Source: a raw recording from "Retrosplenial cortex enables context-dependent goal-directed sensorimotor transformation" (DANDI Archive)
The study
Thirsty head-fixed mice learn to lick for water within 1 s of a 3 ms deflection of one whisker, but only during one of two background noises, which alternate every 20 trials; licking after a tone is always rewarded. The authors ask how context changes cortical activity from sensation to movement.

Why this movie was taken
It is one of many imaging sessions, not chosen for what it shows. Awake mouse PB189, left dorsal cortex, widefield through the cleared skull. Marker jRGECO1a (mouse line inferred): brighter means more neuronal population calcium; blood volume also alters brightness. One dF/F panel, anterior right, lateral up, midline along the bottom; the top right corner is outside the brain and can flicker with movement. Brown noise (whisker not rewarded). Whisker deflections at 2.9 and 13.8 s, no-stimulus trial at 25.0 s; no lick response in any; other movements not listed. Approximate positions (x, y %): whisker S1 36,42; whisker S2 34,26; whisker M1/M2 70,81; retrosplenial 43,90. 200 frames, 0-29.85 s, each averaging 15 raw frames (0.15 s), so faster sequences are blurred. Each pixel's 25th percentile is subtracted; scale -3.4% to +6.8%. No haemodynamic, motion or bleaching correction here; single cells unresolved.

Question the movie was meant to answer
Does cortical fluorescence change around whisker deflections in the unrewarded context, where and when, and how does this compare with the no-stimulus trial and spontaneous changes?

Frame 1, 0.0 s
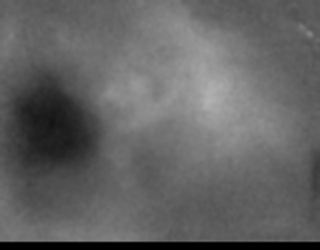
The dorsal cortex of this awake mouse is already unevenly active almost 3 s before the first whisker deflection, so any evoked response will ride on ongoing activity. jRGECO1a reports pooled calcium from many neurons and their processes, mostly in the upper layers. In mice generally, a whisker deflection drives brainstem and thalamic neurons that excite contralateral whisker S1 and S2 within tens of milliseconds. These areas project to whisker motor cortex, and in trained animals activity can spread to frontal areas that prepare licking. Here brown noise signals that the whisker is unrewarded, so the test is how far the sensory signal travels when no lick follows.

At this moment the anterolateral cortex, probably forelimb and orofacial sensorimotor territory, has the highest signal, perhaps reflecting spontaneous movement or arousal. Whisker S1 and S2 are modestly raised, with small brighter patches nearby, whereas whisker motor and much of medial cortex lie close to baseline. A posterior region, probably visual cortex, is well below its own usual low level. Its neurons may be in a quiet phase, but increased blood volume absorbing light could produce the same dip. One frame cannot separate these or show which way activity is moving.

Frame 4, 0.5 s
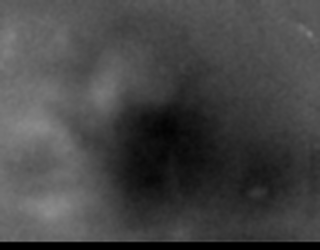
Before any whisker deflection, a spontaneous trough in activity sweeps through the cortex, probably a brief synchronised quiet phase of the kind seen in awake rodents at rest. By 0.3 s the posterior, probably visual, cortex has fallen below the display floor, with the low signal reaching retrosplenial cortex and the medial side of whisker S1. One frame later the posterior territory has rebounded slightly above its own low level. The trough now lies further forward, over medial parietal and probably trunk and limb sensorimotor cortex, with a shallower decline toward whisker motor cortex. The anterolateral cortex has lost its initial elevation, while a patch at the lateral-posterior edge of whisker S1 stays modestly raised.

The posterior rebound, several percent within about 0.15 s, is fast for blood volume, which usually changes over about a second, so neuronal calcium is now the likelier main source, though movement is not excluded. With 0.15 s averages, a travelling wave and staggered local silences look alike. Swings this large could mask a whisker response.

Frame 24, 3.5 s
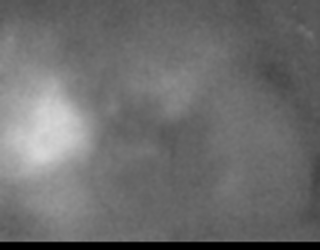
The whisker sensorimotor network switches on half a second before the first deflection, rebounding from a widespread quiet phase, so that activity cannot be a response. Troughs recur rather than persist: one ends by 0.6 s, when anterior S1 bursts to about 5%, another silences anterior S1 and frontal motor cortex at 1.7 s, and the largest takes posterior and medial cortex below the display floor at 2.3 s. By 2.4 s, whisker S1 has jumped from about -1% to over 4%, together with S2, a focus near whisker motor cortex and a midline strip including retrosplenial cortex. Self-generated whisking or release from synchronous silence could drive this, but whisking is unmeasured.

Whisker S1 falls back to 0.2% at 2.7 s, then climbs to 1.7% in the frame containing the deflection and 2.9% in the next, with S2, medial parietal or limb cortex and whisker motor cortex raised. The last step has a suitable delay for an evoked component, but much of the rise had already begun and spontaneous changes can be as large.

By 3.5 s the whisker foci have faded and probable visual cortex is strongly active, as it was at 0.6–2.1 s, so this may be spontaneous.

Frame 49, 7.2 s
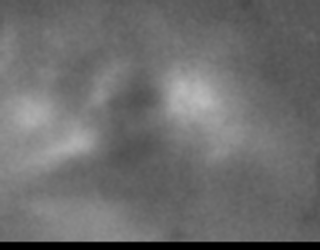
The cortex hands activity between posterior, lateral and anterolateral territories, ending in a large spontaneous burst about 3 s after the deflection. At 3.6 s a focus above 5% appears in lateral temporal cortex, behind the approximate auditory site; at some 0.7 s after the deflection it is too late for the direct whisker volley, and its cause is unknown. Probable visual cortex then peaks at about 6.5% at 4.2 s, alongside a weaker band running forward from whisker S1. S1 falls quiet by 5.0 s, and a focus just anterior to the whisker S1 site returns at 5.4–5.6 s. Anterolateral cortex, probably orofacial and forelimb cortex extending into anterolateral motor areas, rises to roughly 5% at 6.0 s and has collapsed by 6.5 s. A smaller rise follows at 7.2 s in probable forelimb or orofacial S1.

As the burst fades, a compact island at the whisker S1 site reaches about 3.5% at 6.3 s and halves by the next frame. No deflection explains it, so this spot can fire on its own or through self-generated whisker contact.

Such quick rise and fall favours neuronal calcium over blood volume. A face or forelimb movement could recruit the anterolateral areas, but movement is unrecorded. Whisker motor cortex stays weak, unlike the pattern before the deflection.

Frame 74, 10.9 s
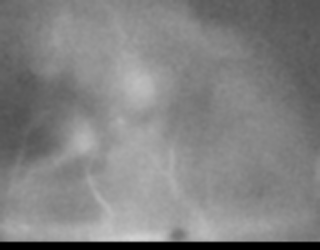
Sensorimotor cortex fires three large spontaneous bursts in different territories, and a cortex-wide activation follows, all before the next deflection. Anterolateral, probably orofacial, cortex exceeds the display range at 7.5 s, and anterior S1 reaches about 6.5% at 8.3 s while probable visual cortex is active separately. By 8.9 s whisker S1 and nearby lateral cortex are quiet and medial limb or trunk cortex switches on. This focus rises to the display ceiling by 9.3 s, extends anterolaterally at 9.8 s, stays strong past 10 s and fades as activity rises in S1/S2 and anterolateral cortex, which peak at 10.2–10.5 s. That order would fit face movement followed by a limb or posture shift with arousal, but none is measured.

By 10.9 s a weaker, broad elevation remains, strongest along the midline, while the probable visual cortex has dropped low. The fast focal bursts favour neuronal calcium; the later global rise is less certain, because vessel outlines appear with it, suggesting vascular change or brain motion. Such spontaneous events could far outweigh a modest whisker response.

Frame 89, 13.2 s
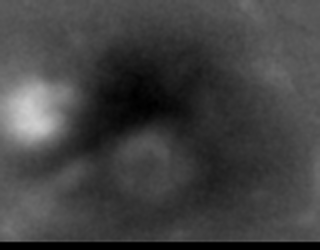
The sensorimotor cortex goes from a sequence of spontaneous bursts to a deep quiet phase about 0.6 s before the second deflection. At 11.4 s the whisker S1 territory, medial limb or trunk cortex and probable visual cortex are active in separate patches. Activity then strengthens in anterior S1 by 11.7 s and anterolateral cortex by 12.0 s, while the visual patch develops a quiet centre, as if its activity had spread outward. After a broad dip at 12.4 s, anterolateral cortex fires again at 12.9 s, although posterior S1 and medial areas are already low.

By 13.2 s whisker S1 and neighbouring forelimb cortex lie near the display floor, while posterior visual cortex has surged. Losing several percent within 0.3 s suggests synchronous neuronal silence rather than a vascular change alone, though movement could contribute. The vessel outlines have faded, so the earlier broad rise may have been partly artefact. Whisker S1 may recover spontaneously from this trough, which could mimic an evoked response.

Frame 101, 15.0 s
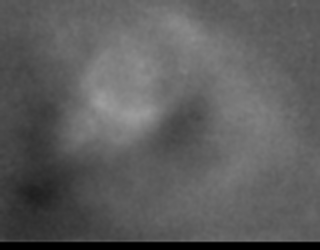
The second deflection reaches a cortex in a deep, widespread quiet phase, and whisker S1 then switches on with the timing expected of an evoked response. At 13.7 s S1 and much of frontal cortex lie below or near the display floor. A patch in anterior S1 recovers at 13.8 s, in the stimulus frame and away from the whisker site, so it is probably spontaneous. One frame later, at 13.9–14.1 s, the whisker S1 site jumps from about -2.4% to 2.8% with a sharp island at its expected position. S2, medial cortex and whisker motor cortex rise too, while tongue and jaw cortex stays below baseline. By 14.1 s S1 is back near 0%.

In other mice a deflection excites S1 and S2 first, then whisker motor cortex [PMC8285666], and the early S1 response is similar in quiet hits and misses [PMC6331430]. A brief response without orofacial recruitment would therefore suit a trial without licking. Yet the whole cortex is rebounding from silence, S1 made an equal jump at 2.4 s without a stimulus, and flicker outside the brain suggests movement. I think an evoked component likely, but one event cannot prove it.

Activity moves to an anterolateral band by 14.4 s, as posterior and retrosplenial cortex go quiet. Whisker S1/S2 strengthens again at 15.0 s, too late for the direct volley.

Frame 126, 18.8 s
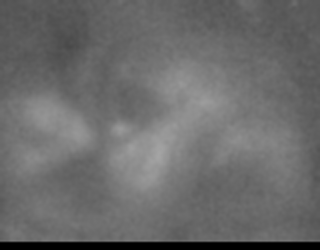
The sensorimotor cortex alternates between short silences and bursts, with no stimulus since 13.8 s. Whisker S1/S2 has already fallen quiet at 15.2 s. Anterior S1 then fires repeatedly, at 15.5, 16.1 and 16.5 s, the last above 5%, with a widespread trough at 15.9 s between the first two. At 16.2 s probable visual cortex falls below the display floor, rebounds within a frame to about 2%, then goes low again at 16.5–16.7 s. Flips of several percent in 0.15 s favour neuronal calcium over blood volume.

Anterolateral, probably forelimb and orofacial, cortex is strongly active at 16.8 s, silent at 17.6 s and active again at 18.1 s. From 16.8 s the medial visual edge stays active while its centre is often low, so a shared movement or vascular artefact cannot easily explain the switching. Repeated movement or synchronised active and quiet states are possible; neither is measured.

By 18.8 s activity is moderate and patchy. A small weak focus appears at the whisker S1 site at 15.6 s and another just medial to it at 18.6–18.8 s. These show that islands form there without a listed stimulus, so the island at 13.9–14.1 s is not evoked by position alone, although neither is as strong or as widely accompanied.

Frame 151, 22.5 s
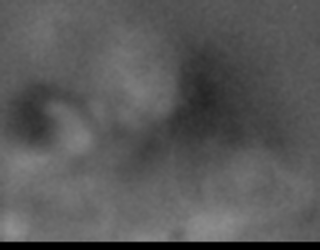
Two sensorimotor territories take turns bursting over about 2.5 s with no stimulus, and then fall quiet. A broad anterolateral activation at 19.1–19.4 s ends with two foci, one just anterior to whisker S1/S2 and one in probable forelimb cortex, while probable visual and medial posterior cortex fall low. Anterior S1 stays active to 20.0 s, then goes quiet as the forelimb and orofacial territory fires from 20.1 s, reaching about 6% at 20.6 s. Anterior S1 returns at 20.9 s as the anterolateral signal fades, and exceeds the display range at 21.6 s in one of the strongest bursts so far. This near-alternation shows that the populations are partly independent and may inhibit or succeed one another; repeated face or forelimb movement is another explanation.

From 21.0 s the posterior territory switches on as a wedge, sharp-edged by 21.3 s, which resembles an areal border and strengthens its assignment to primary visual cortex. By 21.9 s activity has shifted to medial limb or trunk cortex, with a small focus at the whisker S1 site, again without touch.

By 22.5 s probable orofacial S1, anterior to the whisker field, and part of visual cortex are low. Silence after the bursts is likely, but delayed blood-volume increases could deepen both troughs.

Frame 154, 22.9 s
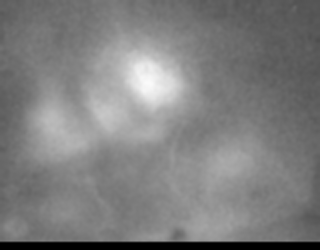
The whisker sensorimotor network switches on by itself about 2 s before the no-stimulus trial, in a pattern that could pass for a sensory response. Lateral S1 is already slightly raised at 22.6 s while the cortex just anterior to it sinks further. By 22.8 s S1 splits into two foci, one close to the whisker S1 site and a stronger one anterior to it, which nears the display ceiling at 22.9 s. These foci grow in place rather than travel, suggesting local recurrent excitation.

A weaker focus just lateral to the whisker motor site becomes clear at 22.9 s, after S1. This fits S1-to-motor spread or spontaneous whisking, but visual cortex rises alongside S1, so arousal or broader movement is also possible. Medial posterior cortex dips only briefly, at 22.8 s.

The visual trough fills within about 0.3 s, which weakens my suggestion that delayed blood volume deepened it and favours neuronal silence.

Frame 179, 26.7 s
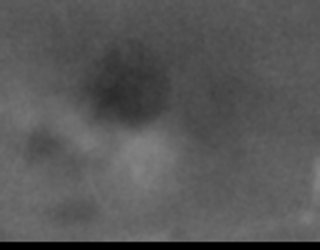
The sensorimotor cortex cycles through bursts and silences straight across the no-stimulus trial, without an abrupt whisker-like event at its start. The S1 foci disperse into an anterolateral arc by 23.6 s as probable visual cortex peaks. Medial posterior cortex is deeply quiet at 24.1 s while probable orofacial S1 stays active. One frame later, at 24.3 s, whisker S1 jumps to 3.6% with S2, a focus near whisker motor cortex and the midline. This is 0.7 s before the trial, so the whisker network can ignite unaided.

At 24.9 s, visual cortex forms a wedge with a dimmer centre, medial limb or trunk cortex is raised and whisker S1 is only about 1%. S1 then climbs gradually to 3.7% by 25.5 s within a broad posterior activation. At 26.1–26.3 s anterior S1 beside the whisker site reaches the display ceiling, and whisker motor cortex rises to about 4% with it. By 26.7 s S1 is silent, consistent with synchronous firing followed by refractoriness or inhibition, although delayed blood volume may deepen the trough.

The no-stimulus trial therefore lacks the one-frame jump seen after 13.8 s, and its S1 rise takes about 0.6 s. But the ignition at 24.3 s has much the same pattern, so a single jump cannot be assigned to touch with certainty.

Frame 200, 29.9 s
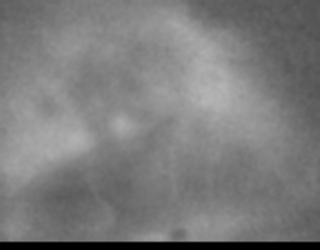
The cortex keeps alternating between local silence and activation without a stimulus. At 27.3 s, posterior S1 and much of probable visual cortex fall below the display floor, yet a small focus relights in lateral anterior S1, inside the territory silent at 26.7 s, and by 27.6 s anterior S1 bursts above 5%. That quick return weakens my suggestion that delayed blood volume deepened that trough.

By 27.8 s, activity moves to medial parietal, limb or trunk cortex. Anterior S1 and a patch just lateral to the whisker motor site are active together at 28.2 s and more strongly at 29.4 s, separated by an anterolateral burst at 28.8–29.1 s. Anterior S1 then bursts to about 6% at 29.7 s. Repeated spontaneous whisking through coupled S1 and motor circuits would fit, but whisking is unmeasured.

At the end, probable visual cortex recovers as a sharp-edged wedge, while a small focus just medial to the whisker S1 site, faint at 29.4 s, strengthens in place. Its resemblance to earlier islands suggests local recurrent firing can produce them without touch. The movie thus holds one good candidate for an evoked response, just after 13.8 s, but no proof; aligned averages over many trials are needed.

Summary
The dorsal cortex of this awake mouse generates its own alternating bursts and silences, and whisker input must register on top of them. Known thalamic, local and long-range connections probably shape this activity, together with arousal and unmeasured movement. Troughs crossed the cortex at 0.3–0.5 s and again at 2.3 s; one frame later whisker S1, S2, the midline and a focus near whisker motor cortex rose together, before the first deflection. Anterolateral cortex burst at 6.0 and 7.5 s, anterior S1 at 8.3 s, and medial limb or trunk cortex at 9.0–10.2 s, merging into a broad rise at about 10.4 s. Sensorimotor cortex was deeply quiet from 13.2 s to the second deflection, and whisker S1, S2 and motor cortex jumped within 0.3 s of it. Anterolateral cortex and anterior S1 then burst repeatedly at 16.5–21.6 s, and S1 with lateral whisker motor cortex at 22.9 s. Bursts and silences continued through the no-stimulus trial to the end. Rapid changes favour neuronal calcium, although blood volume and motion remain uncorrected.

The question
The movie answers this partly. After the second deflection (13.8 s), whisker S1 rises from about -2.4% to 2.8% in one frame (13.9–14.1 s), with a sharp island at the expected site, weaker rises in S2 and whisker motor cortex, and tongue and jaw cortex still below baseline; it is over in about 0.15 s. An evoked response is likely there, but the cortex was also rebounding from silence, and similar S1 and motor jumps occur unprompted at 2.4 s (5.4%) and 24.3 s (3.6%). Around the first deflection S1 climbs only from 0.2% at 2.7 s to 2.9% at 3.0 s, and part of that begins no later than the stimulus frame, so it is weak evidence. At the no-stimulus trial S1 makes no such jump but drifts up to 3.7% over about 0.6 s, and anterior S1 bursts at 26.3 s. Two deflections and 0.15 s averaging cannot separate evoked from spontaneous activity with certainty. The movie cannot test the effect of context, because it contains no rewarded-context trials.

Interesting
1. Small islands recur at or beside the whisker S1 site, once just after a deflection (13.9–14.1 s) and several times without one (6.3, 15.6, 18.8, 21.9 and 29.9 s). They may be barrel-scale recurrent assemblies that touch can also recruit, or reflect self-generated whisker contacts. Recurrence is fairly certain, the cause is not. Map single-whisker responses, film the whiskers, and test whether islands persist when the whiskers are still.

2. Probable visual cortex forms a crescent or dim-centred patch (11.7–12.0, 22.5 and 24.9 s). Activity may spread outward, leaving silence behind, or retinotopic subregions may switch separately. I am moderately sure of the pattern and unsure of spread. Faster imaging, retinotopic mapping and haemodynamic correction would separate these.

3. Some activity stops at sharp edges: the posterior wedge at 21.3 and 29.9 s, and the curved medial margin of S1 at 15.0 s. Areal borders, perhaps reflecting thalamic input, could confine it. I am moderately confident. Registering sensory maps and post-mortem cytochrome oxidase staining to the edges, then silencing the matching thalamic nucleus, would test this.

